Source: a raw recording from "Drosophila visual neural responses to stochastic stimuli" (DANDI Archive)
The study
The authors image neurons of the motion-detection circuit in the optic lobe of living fruit flies during visual stimulation. They alter ion channel expression in single cell types to ask how the timing of the inputs to the direction-selective T4 and T5 cells affects speed tuning. Tm3 is an excitatory medulla input to T4 (light edges).

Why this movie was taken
It is one of many recordings in the collection, made to measure the response dynamics of individual cell types. This is a female control fly (Tm3_ArcLD, no manipulation listed); other flies carry RNAi against slowpoke or cacophony in Tm3. The single grey panel is two-photon fluorescence (930 nm) of the voltage indicator ArcLight in Tm3, which dims slightly on depolarisation. The clip is a 59.69 s excerpt (195 frames, about 0.31 s apart, assuming 13 Hz imaging; the file also lists 3 Hz), each frame averaging 4 raw frames, with 1 px smoothing, fixed contrast and 2x enlargement. Stored frames appear already motion-corrected, which can leave black margins and jumps. Stripes or uniform flicker are probably stray stimulus light. Voltage signals may be too small to see. Stimulus content and times, scale and orientation are not recorded.

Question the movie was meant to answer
How does Tm3 fluorescence, as a report of membrane voltage, vary over time during visual stimulation in a control fly?

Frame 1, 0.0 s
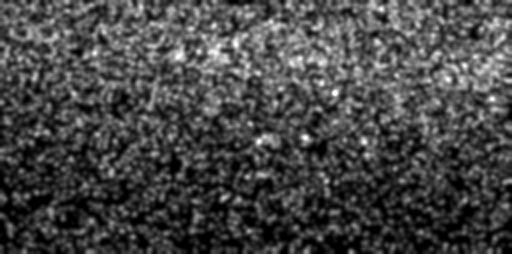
Tm3 neurons carry light-increment signals through the medulla, and each gathers L1 input from several neighbouring columns (PMC4496578). From other work, photoreceptors drive lamina cell L1, which hyperpolarises to light; its glutamatergic output is inhibitory, so Tm3 depolarises to brightening. That inversion is not one synapse's work: Tm3 keeps its ON responses when it alone loses the GluClα receptor, and GABA also contributes (PMC6845231). Tm3, probably cholinergic, contacts the shafts of T4 dendrites in medulla layer M10 (PMC5435463), where its timing relative to the other T4 inputs helps set direction selectivity and speed tuning. Calcium channels (cacophony) and calcium-activated potassium channels (slowpoke) could shape that timing; this fly, with no listed manipulation, supplies the normal reference.

ArcLight sits in the Tm3 membrane and dims on depolarisation, so an ON response should appear as a small, brief loss of fluorescence. Here the Tm3 membrane forms a broad, diffuse band, probably tightly packed arbors from neighbouring columns. A few compact spots lie in the dimmer neuropil beside it, too few and too noisy to name as axon terminals. The frame cannot settle which medulla layer this is.

The cells' voltage is unknown: one frame gives no baseline. Photon noise makes most of the grain, and averaging over about 0.3 s would blur Tm3's fast transients, so only repeated changes, across the layer or in particular columns, would be persuasive.

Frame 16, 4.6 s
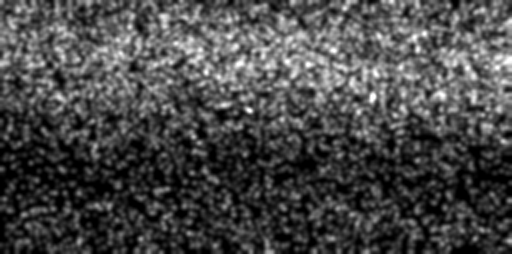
The Tm3 layer rests until 4.3 s and is then disturbed, but not in a way that reads as voltage. The arbors stay a broad, diffuse band of steady brightness for the first four seconds, so this is the best baseline so far. At 4.6 s the band brightens by roughly a tenth, its edge sharpens, and the neuropil beside it darkens by about a third.

Taken as ArcLight alone, brightening would mean Tm3 hyperpolarised, as it should when light dims. But patches with dense arbors and the sparser stretches between them gain about the same amount, whereas an ArcLight change should be largest where there is most labelled membrane. A Tm3 response also need not darken the dim neuropil. The gain and the loss each run along whole scan lines, with nearly the same depth profile at both ends of the layer. Stray stimulus light fits this best: each scan line is recorded at a slightly different moment, so a screen that starts to flicker adds light to some depths and removes it from others. The stimulus may therefore have just begun, though its times are not recorded.

A repeated brightening confined to the densest arbors would revive the voltage reading.

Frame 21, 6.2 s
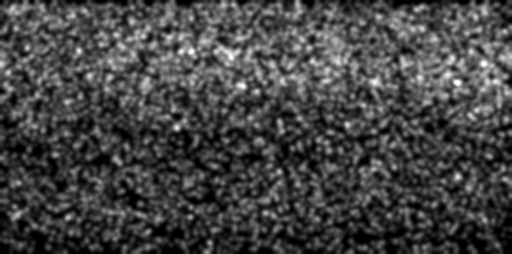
The Tm3 layer gives no readable voltage response here; the disturbance that began at 4.6 s continues and changes depth from one frame to the next. The arbor band stays distinct through about 5.2 s. By 5.8 s it loses contrast, mainly because the dim neuropil beside it brightens while the arbors fall back near their resting level. At 6.2 s the band partly re-forms, fainter than before. If Tm3 had depolarised, ArcLight would dim in the arbors, but that would not brighten neighbouring neuropil that carries little label.

Stray stimulus light falling on different scan lines explains both zones. Movement of the living brain was the obvious alternative, since muscle activity or haemolymph pulsation can shift it, but the denser patches of arbor show no displacement large enough to detect. Blank margins along the field edge at 5.8 and 6.2 s show that the registration shifted the picture, not that the tissue moved by that amount.

The brightening at 4.6 s lasted about 0.6 s and then gave way to an opposite pattern. That fits a flickering screen better than a hyperpolarised layer, but a small voltage change hidden beneath the added light cannot be excluded.

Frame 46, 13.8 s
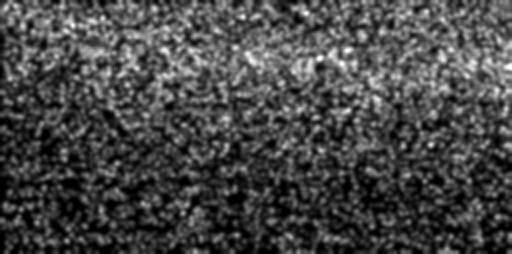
The Tm3 arbors come through a disturbance of about five seconds and return to rest, with no voltage response that can be read. The layer brightens again near 7.4 s and from 8.3 to 8.6 s, when the zone beside it is dark, so the repeat I asked for after 4.6 s is not confined to the arbors. At 9.2 s the lit zone ends in a nearly straight step deep in the neuropil, with dark tissue beyond. Tm3 membrane voltage cannot make a straight edge in tissue with little label, whereas a screen that changes while the scan passes that depth would.

From about 9.8 s the frames become alike and stay so to 13.8 s. The arbors look softer, grading into the neuropil, but this is the same appearance and brightness they had before 4.6 s. The softening is therefore a return to baseline, probably a pause in the stimulus, and not loss of focus or of ArcLight.

Tm3 may well have responded during the disturbance. Its transients are known to be brief and the expected dimming is small, so silence cannot be inferred.

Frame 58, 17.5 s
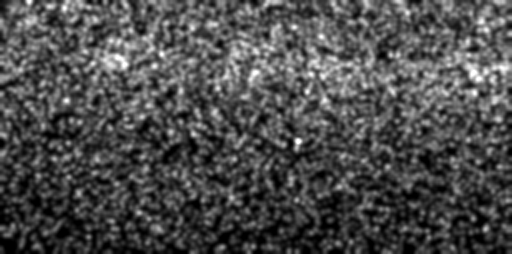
The Tm3 layer enters a second disturbed period at about 14.5 s, ten seconds after the first began, still without a readable voltage response. The arbors stand apart from dimmer neuropil at 14.5 s, blur through 15.7 and 16.3 s, are almost lost at 16.9 s, then faintly return by 17.5 s. The loss at 16.9 s comes from the neuropil, whose signal rises by nearly half while the arbors hardly change. Depolarisation could dim ArcLight in the arbors but would not lift signal far beyond them, so the layer is being hidden by added light and not silenced or moved. The ten-second spacing suggests alternating stimulus and pause, which would make the pauses the safest baseline.

A compact bright patch in the layer at 17.5 s could in principle be local hyperpolarisation. It lies close to a place where the arbors have been brighter than their neighbours on average, so it is probably denser arbor made more conspicuous by noise.

Tm3 cells have separate, though overlapping, receptive fields, so a patterned stimulus could drive neighbours at different times and largely cancel in the layer average.

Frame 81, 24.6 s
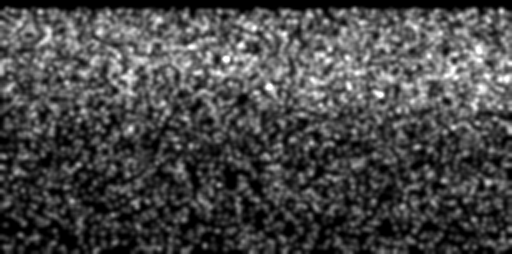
Tm3 passes through a second quiet spell and then a third disturbance, with no voltage change I can separate from stray light. The second disturbance fades by about 19.4 s. From then to 24.3 s the arbors grade into the neighbouring neuropil at a steady brightness, close to that of the earlier rests. At 24.6 s they brighten along their whole length and regain a clear boundary. Hyperpolarisation would brighten ArcLight, but the arbors brightened in this way at 4.6 s too, and the deep signal became uneven again at 14.5 s. Disturbances near 4.6, 14.5 and 24.6 s make a ten-second cycle of about five seconds on and five off. This is probably the stimulus schedule, seen through light leaking into the detector.

A wide blank margin accompanies the sharp layer at 24.6 s, and another was present at 18.5 s. A margin records how far the registration moved the picture, not how well the arbors are resolved.

The arbors' equal brightness from one rest to the next argues against progressive loss of ArcLight, but says nothing about what Tm3 does while the stimulus plays.

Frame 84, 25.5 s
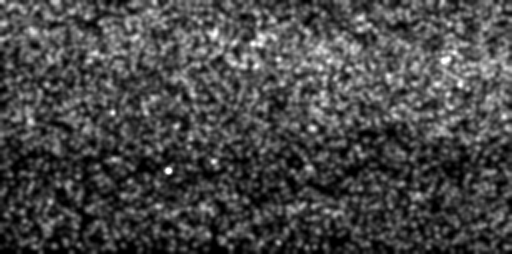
The bright zone over the Tm3 arbors abruptly reaches deeper, but the arbors themselves probably have not moved and no voltage response is readable. The layer holds its place through 25.2 s, bright against dark neuropil. Within about 0.3 s the arbors then look dimmer, the neuropil just beyond them brightens, and the lit zone ends well below the usual arbor edge. Depolarisation could dim ArcLight, but it cannot light neighbouring tissue.

The new edge is straight and lies at a similar depth along most of the field, whereas the arbor layer slants. That is what stray stimulus light falling on a run of scan lines would leave, not the displaced edge of a tilted layer. The blank margin shrinks at 25.2 s and nearly vanishes at 25.5 s, so the registration also shifted the picture, which could blur the arbors a little.

For Tm3 physiology, the danger is a false signal: a fixed measuring region on the arbors would lose light and mimic depolarisation, while one just beyond them would gain light and mimic hyperpolarisation.

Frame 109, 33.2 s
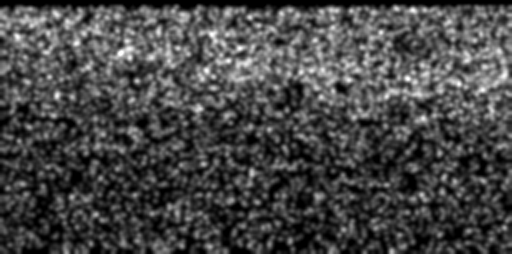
The third disturbance ends and the Tm3 arbors settle back to rest, with no voltage response standing out. At 25.5 to 26.8 s the lit zone seems to reach deep into the neuropil, yet the dense patches of arbor have shifted slightly the other way. The apparent edge is therefore not the layer. The neuropil then fluctuates from frame to frame: added light borders the arbors near 27.4 s, the neuropil turns dark at 28.9 s, and by 29.5 s the boundary is sharp again. From about 29.8 s the layer keeps its resting brightness through 33.2 s.

The return was thus a series of rapid flickers that stopped after about five seconds, not a slow drift of the brain. It does not imitate a sustained depolarisation once single frames are compared.

The blank margin comes and goes between 30.8 and 33.2 s although the light is steady, so part of the registration shift is its own wandering. It could smear fine Tm3 branches slightly. Small dark gaps among the arbors at 33.2 s could be unlabelled processes, but are probably noise.

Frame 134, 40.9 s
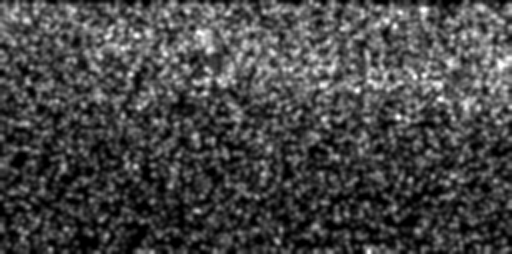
A fourth disturbance, from about 34.5 to 39.4 s, passes over the Tm3 layer on the same ten-second schedule, and no voltage response is readable. The layer stands out from the neuropil at 34.5, 35.7 and 36.9 s, nearly dissolves at 38.5 s, and is back at its resting contrast by 40.9 s. At 38.5 s the neuropil brightens well beyond the layer's edge while most of the arbors stay near their resting level, so the arbors are masked more than they are dimmed. Depolarisation would not add that light.

A faint deeper band appears at 35.7 and 36.9 s. Tm3 is known to branch in several medulla layers, but this band changes together at both ends of the field and is absent at rest. A second arbor level would stay in place between stimulus periods, so stray light is the better reading.

The bright clump among the arbors at 40.9 s lies in a patch that has been modestly brighter on average. It may be denser arbor raised further by noise, and it does not establish different voltages in neighbouring columns.

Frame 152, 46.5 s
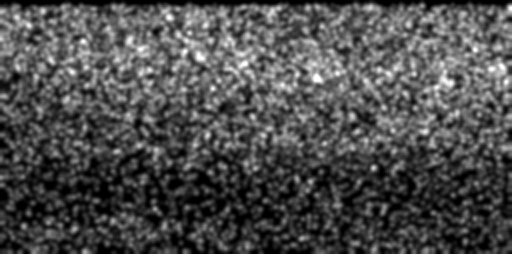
Tm3 rests and is then overlaid by a fifth bout of stray light; no voltage response is readable, and the deeper edge at 46.5 s is not an arbor boundary. The arbors grade softly into darker neuropil from 41.8 to 44.3 s, with their edge slanting along the layer as in earlier rests. The deep signal becomes uneven again at 44.6 s. At 45.5 s the neuropil brightens well beyond the arbors, and at 46.5 s the signal ends in a nearly straight step deep in that neuropil, at almost the same depth across the field. Hyperpolarised Tm3 membrane would brighten where the arbors lie, not add fluorescence to the tissue beyond.

Bright clumps within the arbors lie at nearly the same places at 43.7 and 46.5 s. They match patches that have stood above their neighbours throughout the movie, so they are probably real structure: dense Tm3 arbors, or cells with more ArcLight. The clumps move only slightly deeper at 46.5 s while the apparent edge moves much farther, so tissue displacement cannot explain the widening.

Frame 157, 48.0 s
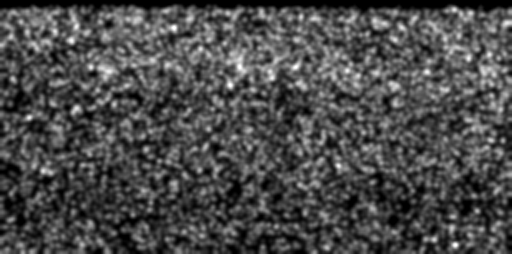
Tm3 still gives no readable voltage response. The deep step at 46.5 s has softened within about 0.3 s, and by 47.1 to 47.7 s the arbors again form a narrower band, so the step was not a lasting edge of the layer. At 48.0 s the arbors look dimmer while the neuropil beyond them brightens, nearly erasing the contrast. Depolarised Tm3 could dim in ArcLight, but densely and sparsely labelled stretches lose about the same amount, and the deeper gain needs another source. Less stray light on the arbors' scan lines and more on the deeper ones accounts for most of both.

At 47.1 and 47.4 s the extra signal lies deeper, separated from the arbors by darker tissue. A patch of added light that changes depth this quickly fits a screen flickering during the scan. The arbor clumps sit slightly deeper than usual at this time, by much less than the light moves, so movement or registration adds only a little.

Physiologically, added light would oppose the ArcLight dimming expected when Tm3 depolarises to brightening. If it is locked to the stimulus, averaging repeats would not remove it.

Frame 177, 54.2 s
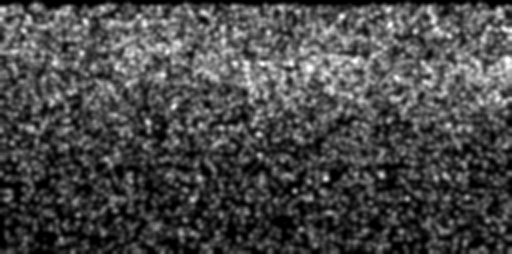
Tm3 still gives no readable voltage response as the fifth disturbance ends and a quiet spell follows. The arbors stand out against dark neuropil by 48.9 s, less than a second after being nearly lost. From about 49.5 s the flicker stops, and through 53.2 s the arbors grade softly into the neuropil at their usual resting brightness. That the layer always returns to this level shows that its membrane and ArcLight are still there.

At 54.2 s the arbors brighten modestly while the neuropil beyond them, presumably mostly unlabelled neurites and glia, stays at rest. Hyperpolarisation could do this, but a small gain in one frame is barely outside the resting scatter, and a little light on the arbors' scan lines would look the same.

The layer's inner edge lies deeper toward the same end in every rest, which probably reflects a tilted or curved medulla layer. Several of the brighter patches at 54.2 s fall close to places that are bright on average, so they are probably denser arbors; they do not show that neighbouring columns differ in voltage.

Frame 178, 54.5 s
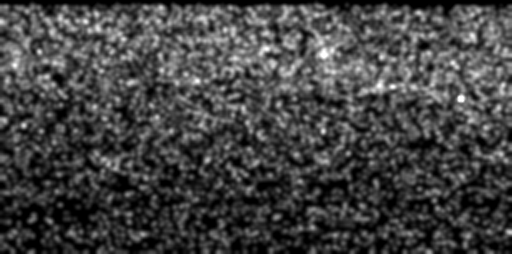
Tm3 still gives no voltage response I can read: the arbor layer that had just brightened at 54.2 s falls slightly below its resting level within about 0.3 s. This is the direction ArcLight takes when Tm3 depolarises, and the neuropil beyond the arbors shows no clear change, so stray light is a less obvious explanation here than in earlier episodes. The densest patches lose most and the sparser stretches do not, as a change in labelled membrane would predict. But the loss of contrast is only about twice what noise produces between single frames, so it is a candidate for depolarisation and no more. A small change of focus could also dim the arbors. The blank margin barely changes, so motion correction registered little new shift; drift in depth would escape it.

One compact bright spot now stands exactly where the arbors are brightest on average, so it is probably part of a dense Tm3 arbor. The short bright row near the layer's inner edge is isolated. Neither shows single Tm3 columns at different voltages.

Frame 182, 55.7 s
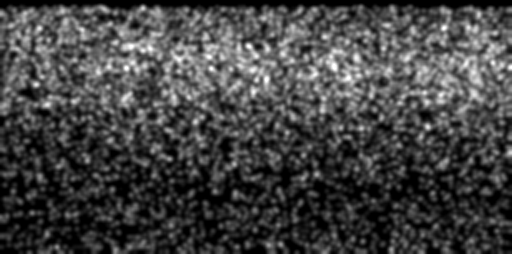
Tm3 still gives no voltage response I can read: a sixth disturbance has begun, ten seconds after the fifth, and its arbor layer regains its brightness by 55.7 s between flickers. Hyperpolarisation would brighten ArcLight in the arbors, but the neuropil beyond them goes through its own sequence. Extra signal runs on from the arbors to a deep edge at 54.8 s, lies as a weaker zone beyond them at 55.1 s, forms a separate faint band past a darker strip at 55.4 s, and is gone at 55.7 s, when the neuropil is darker than at rest. This resembles the separation at 47.1 to 47.4 s, and suggests stray stimulus light crossing the scan rather than Tm3 activity spreading between layers.

The blank margin nearly vanishes at 54.8 s and returns by 55.1 s. Across the movie so far the arbors tend to lie deeper when this margin is wide, so the registration itself shifts them. It can therefore smear Tm3's finer branches without real brain movement, and a fixed measuring region would see small changes that have nothing to do with voltage.

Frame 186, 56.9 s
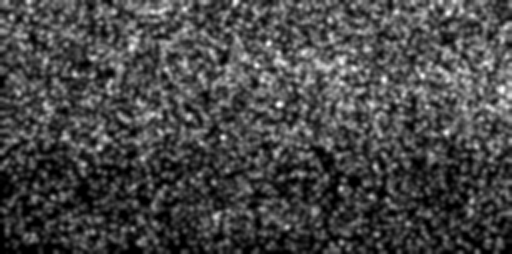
Tm3 still gives no readable voltage response as the sixth disturbance continues over its arbor layer. The arbors stand clear of dark neuropil at 56.0 s, lose contrast at 56.3 s as the tissue beyond them brightens, and partly re-form at 56.6 s above a weaker zone that ends before the deepest tissue. By 56.9 s they are dimmer and the lit zone ends deeper, in an edge that is nearly level across most of the field and not slanted like the arbors. Depolarisation could dim ArcLight, but would not brighten the neighbouring neuropil, and the depth pattern is almost the same at both ends of the field. Stray light that changes while the scan is under way explains it.

These swings belong to one stimulus period and are not separate events. Six bouts, starting near 4.6, 14.5, 24.6, 34.5, 44.6 and 54.8 s, now establish the ten-second rhythm, with about five seconds of steady light between them.

A slightly brighter clump of arbors lies at nearly the same place at 55.7, 56.0, 56.6 and 56.9 s, where the arbors have been brightest throughout. It is probably real structure, so the layer did not move as far as its apparent edge.

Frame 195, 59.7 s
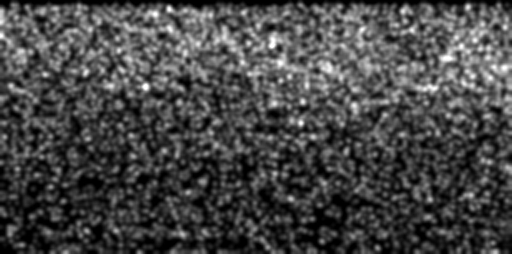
Tm3 ends the excerpt without a voltage response readable in any one frame, but its arbors still hold ArcLight. The layer stands out sharply at 57.2 s, nearly dissolves at 57.8 s, is resolved again from 58.5 to 59.1 s, then grades softly into the neuropil by 59.7 s. That last softness resembles the earlier quiet spells, as the sixth disturbance dies away after 59.4 s.

The clearest evidence comes at 58.8 s: the arbors keep their boundary while a weaker zone beyond them ends in a straight step before dark, deep tissue. By 59.1 s the deepest tissue has also brightened, yet the arbor edge has barely moved. Tm3 hyperpolarisation would brighten labelled membrane, not spread signal this way, so stray stimulus light is the better explanation. At 57.8 s, too, light has shifted from the arbors' scan lines to deeper ones, although misalignment may add to the blur.

Light increments may be depolarising Tm3 throughout, but no frame here shows its response or timing. That would need stimulus times, column-by-column measurement and separation of stray light, since light locked to the stimulus could mask ArcLight's small dimming.

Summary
In work on other flies, light drives photoreceptors and L1, whose inhibitory glutamatergic output helps Tm3 depolarise to brightening, although GABA and other synapses share the inversion (PMC6845231). Tm3, probably cholinergic, then excites T4 dendrites (PMC5435463). ArcLight in the Tm3 membrane should report each depolarisation as a slight dimming. Here Tm3 arbors form one diffuse, slanting layer beside darker neuropil, with brighter clumps that stay in place throughout. The movie alternates about five seconds of rest with about five of disturbance, starting near 4.6, 14.5, 24.6, 34.5, 44.6 and 54.8 s. At rest the arbors keep nearly the same brightness from first to last, so ArcLight is not being lost. In each disturbance light is added to or removed from whole scan lines, often far from the arbors and in straight steps, as at 9.2, 46.5 and 58.8 s. This is probably stimulus light reaching the detector, and it causes most of the apparent blurring, sharpening and shifting of the layer. Brain movement is not needed for the large changes; real displacements are small, and part of them comes from the registration.

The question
No single frame shows how Tm3 voltage varies. Because the stray light is nearly even along each scan line, ArcLight can be judged from how strongly the dense arbors stand out from their neighbours along the layer. By that measure the average does not differ between rest and stimulation (about 0.5 ± 1.7% lower), so there is no large sustained depolarisation. Within the stimulus periods, arbor contrast falls by about 4 ± 1% for each typical rise in stray light in the deep neuropil. It does so in the same frame, and the trend has that sign in all six periods, though it is weak in most. If stray light follows screen brightness, this is the direction expected of Tm3 ON depolarisation. It is a tentative, pooled result found by looking for it; a reaction of the optics or the registration to the light is not fully excluded. Averaging about 0.3 s blunts brief transients, and columns responding at different times could cancel. Stimulus times and column-by-column traces are needed before comparison with RNAi flies.

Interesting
1. Arbor contrast falls as stray light rises, during stimulation. Two of three other Tm3 recordings checked, one control and one with cacophony RNAi, show the same inverse relation during stimulation but not at rest; a second control does not separate the two. Confidence is low to moderate. Test with shielded optics, logged stimulus times and a voltage-insensitive membrane fluorophore in Tm3.

2. The ten-second rhythm supplies stimulus periods and rests although no stimulus times are stored, and the other recordings also show a roughly five-on, five-off pattern. Confidence is high for the rhythm here, moderate that it is the stimulus schedule. Test against the stimulus log.

3. The arbor clumps persist in both halves of the movie, and the layer's inner edge lies deeper toward one end in every rest. The clumps could be dense arbors of single columns or uneven ArcLight expression, and the slant a tilted or curved medulla layer. Confidence is high that both are real, low for their identity. Test with a depth stack, a neuropil marker and sparsely labelled Tm3 cells.

